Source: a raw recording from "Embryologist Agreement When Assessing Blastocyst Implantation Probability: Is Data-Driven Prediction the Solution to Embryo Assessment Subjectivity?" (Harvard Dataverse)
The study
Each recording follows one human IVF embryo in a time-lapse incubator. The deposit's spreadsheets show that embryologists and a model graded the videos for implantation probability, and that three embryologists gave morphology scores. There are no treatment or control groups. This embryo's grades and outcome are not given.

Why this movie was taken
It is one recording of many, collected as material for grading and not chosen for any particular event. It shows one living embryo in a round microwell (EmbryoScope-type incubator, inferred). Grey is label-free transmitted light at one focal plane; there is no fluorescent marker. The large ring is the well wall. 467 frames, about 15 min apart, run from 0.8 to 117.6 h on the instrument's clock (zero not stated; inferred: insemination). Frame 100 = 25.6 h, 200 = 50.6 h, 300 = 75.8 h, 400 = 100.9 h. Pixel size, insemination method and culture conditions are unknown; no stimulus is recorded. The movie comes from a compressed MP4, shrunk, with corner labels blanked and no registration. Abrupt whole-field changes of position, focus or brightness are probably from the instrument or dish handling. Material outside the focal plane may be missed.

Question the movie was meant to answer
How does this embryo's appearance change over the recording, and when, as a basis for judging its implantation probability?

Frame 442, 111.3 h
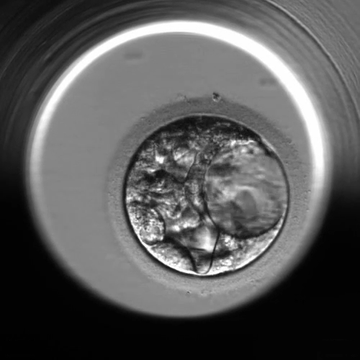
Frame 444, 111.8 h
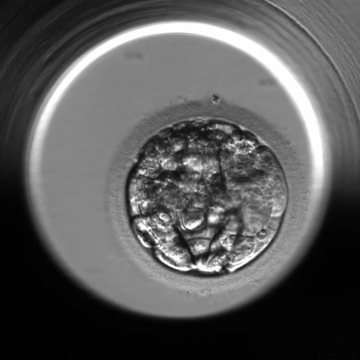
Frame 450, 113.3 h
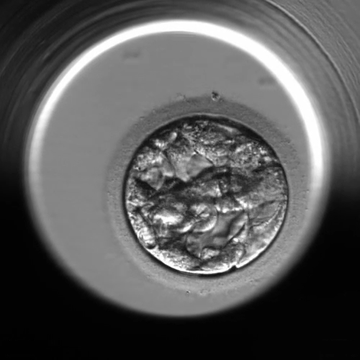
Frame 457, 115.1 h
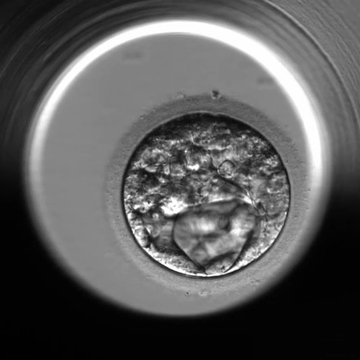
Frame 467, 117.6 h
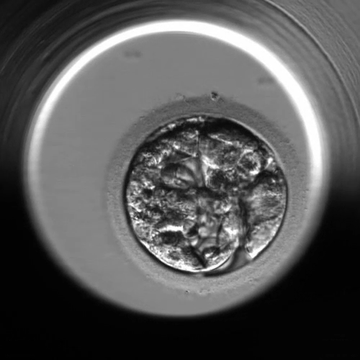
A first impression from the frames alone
Collapse and refill cycles become more frequent as refilling speeds up. Seen: width losses near 106-106.8, 111.6, 114.3, 115.3-115.6 and 117.1-117.6 h, so the intervals shrink from about 5 h to roughly 1-3 h. The first expansion gained about 5% over 2.8 h (103-105.8 h); the last gained about 6% in about an hour (115.6-116.8 h) and reached the greatest width of the recording. Established: blastocysts can collapse when outer junctions yield to luminal pressure. Inference: this resembles a relaxation oscillator in which pumping capacity rises and junctions break and reseal, so the embryo reaches its leak point sooner each time. The peak width also rises, so the leak threshold may be strengthening. The useful idea is that the embryo may lack sealing strength rather than pumping power. There are only five cycles, the second involved a different compartment, and re-spreading of recoiled cells adds to the apparent refill rate.

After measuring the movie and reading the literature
One embryo's refills speed up between partial collapses
Over its last 14 hours on film, one human embryo repeatedly swelled against its shell and shrank, and its later swellings were faster than its early ones, but steadily shorter gaps between the shrinkages could not be shown.

What cannot be tested comes first. This is one embryo, imaged in one plane every 15 minutes, with no marker of leakage, junctions or pressure. The three other movies opened have one or two shrinkages each, so none can test whether refilling speeds up over successive cycles. The cause is therefore open.

What is seen is clear. In its last 14 hours the embryo fills its shell, stretches it, shrinks and fills again. Tracing frames 380-467 gives seven peaks; the swings are about 2 to 10 px against a frame jitter of 0.15 px. The shell edge moves outward and recoils at many angles, while the background changes far less. Focus or stage jumps are unlikely to make the main swings. Single-plane outlines and the sphere assumption do limit the volume figures, and the outline follows the shell where a gap opens, so shrinkage may be underestimated.

Later refills are faster: the slope rises at 5 of 6 successive steps, from 2.5 to 10 px/h. Several measurements soften this. The first step does not rise; the first expansion ended faster than its average; at one matched size the fifth rise is slower than the fourth; the other matched fits mostly have two or three points; the last two rises start from an incomplete shrinkage; and the segments were chosen by eye.

The shortening rhythm is not established. All seven peaks give intervals of 1.75, 1.75, 2.0, 2.8, 1.0 and 1.75 h, with no trend. Leaving out two small dips, which are partly local changes in the outline, returns 5.5, 2.8, 1.0 and 1.75 h, much as the reader saw. Nor do peaks rise steadily: they fall from 169 to 164 px before reaching 174 px.

The likeliest account is ordinary weak contraction in a maturing blastocyst. Easier re-spreading and stretched shell may contribute, as may the loss of a large round space at 111.6 h, after which several cavities share the fluid. Different spaces close at different events, which does not fit a single chamber with one leak threshold. UKUR_1374 also refilled faster after its one collapse (9.7 against 7.2 px/h), though it had already been speeding up slightly.

Partial shrinkage appears in 3 of 3 other movies, two judged by eye. The nearest paper opened, PMC11247853, already describes multiple collapses and the leak-and-reseal idea; PMC6334947 ties expansion rate to outer-cell number. What remains is refill slope by cycle in one embryo, not found in the passages read. The source paper could not be opened; its record describes grading only.

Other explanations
Weights are judgements and overlap; 1, 2 and 4 can coexist with the best explanation.

1. Easier re-spreading of recoiled cells and a pre-stretched shell, without more pumping, about 40% as a real contributor. For: the last rises start from incomplete collapse; UKUR also refilled faster after its collapse. Against: the two refills after the 106-107 h collapse were no faster on average than, or only modestly faster than, the first rise (2.5, 3.5 px/h against 2.5). Untested directly.

2. Change of compartment, about 35% as a contributor. For: the round space disappears at 111.6 h and the three fastest rises follow. Against: slope had already reached 5.0 px/h before that. Untested directly.

3. The reader's oscillator, reaching its leak point sooner each time with a strengthening threshold, about 10%. For: faster refills, highest last peak, and shortening intervals if minor dips are left out. Against: no trend over all six intervals; the last interval is longer than the one before; peaks not steadily rising; several compartments.

4. Cell division or active cell contraction as the trigger, about 20% for some events. Not resolvable at 15 min in one plane.

5. Focus, stage or rotation artefact, about 3% for the main swings. Against: zona displacement at many angles with small background change. For: the largest registration shift (0.65, 0.7 px among frames listed) is at the last peak, and debris sharpness varied by 29%. Rotation could alter which cavities appear in focus. For the two minor dips, a local outline effect is more likely, about 25%.

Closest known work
Nearest: PMC11247853 (opened, passages). AI time-lapse of blastocysts; 1-6 collapses after full blastocyst formation; records shrinkage and recovery duration; most re-expand within 3 h; states that leakage relaxes tension, gaps close and expansion resumes. Same: repeated collapse and the leak-and-reseal idea. Left as new: refill slope against cycle number inside one embryo, which the passages read do not give.

PMC6334947 (opened, passages): human thawed blastocysts; expansion rate rises with trophectoderm cell number, and low cell density goes with repeated contraction. Differs: thawed embryos; initial expansion rate, not successive refills.

PMC6993169 (opened, passages): collapse is >=50% volume loss, less is contraction; the 3-16% events here are contractions. Recounts repeated contraction in rabbit and mouse.

PMC10546075 (opened, passages): meta-analysis; mechanism unclear; weak contraction <20% may help hatching in mouse.

PMC6993166 (opened, passages): contraction and aneuploidy; no successive refill rates in the passages read.

PMC8664257 (opened, passages): Hydra spheroids inflate, rupture and shift to smaller, more frequent cycles. Similar oscillator; different organism, and late amplitude grows here.

PMC12043133 (opened, passages): mouse trophectoderm sodium and expansion; a sodium rise before one collapse.

From memory only, not found in searches: mouse work on lumen pressure and hydraulically gated oscillations.

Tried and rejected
- Steadily shortening intervals: not supported with all seven peaks; undecidable without the two minor dips (4 intervals only).
- Rising leak threshold: peaks fall before rising.
- Well-ring radius as a control: poor fit (sd 1.05 px or worse), not relied on; correlation with size about -0.2.
- Debris sharpness as focus control: variable (29%), correlation -0.33, not decisive.
- Automatic outlines of XEIC and PJSJ: wrong contours, numbers discarded. UKUR outlines before about frame 350 also failed and were not used.
- Not run: independent segmentation of frames 424-438 that excludes the upper-right gap; automatic choice of rise segments; call limit reached.
- A check paper unavailable; a check search refused by limit.

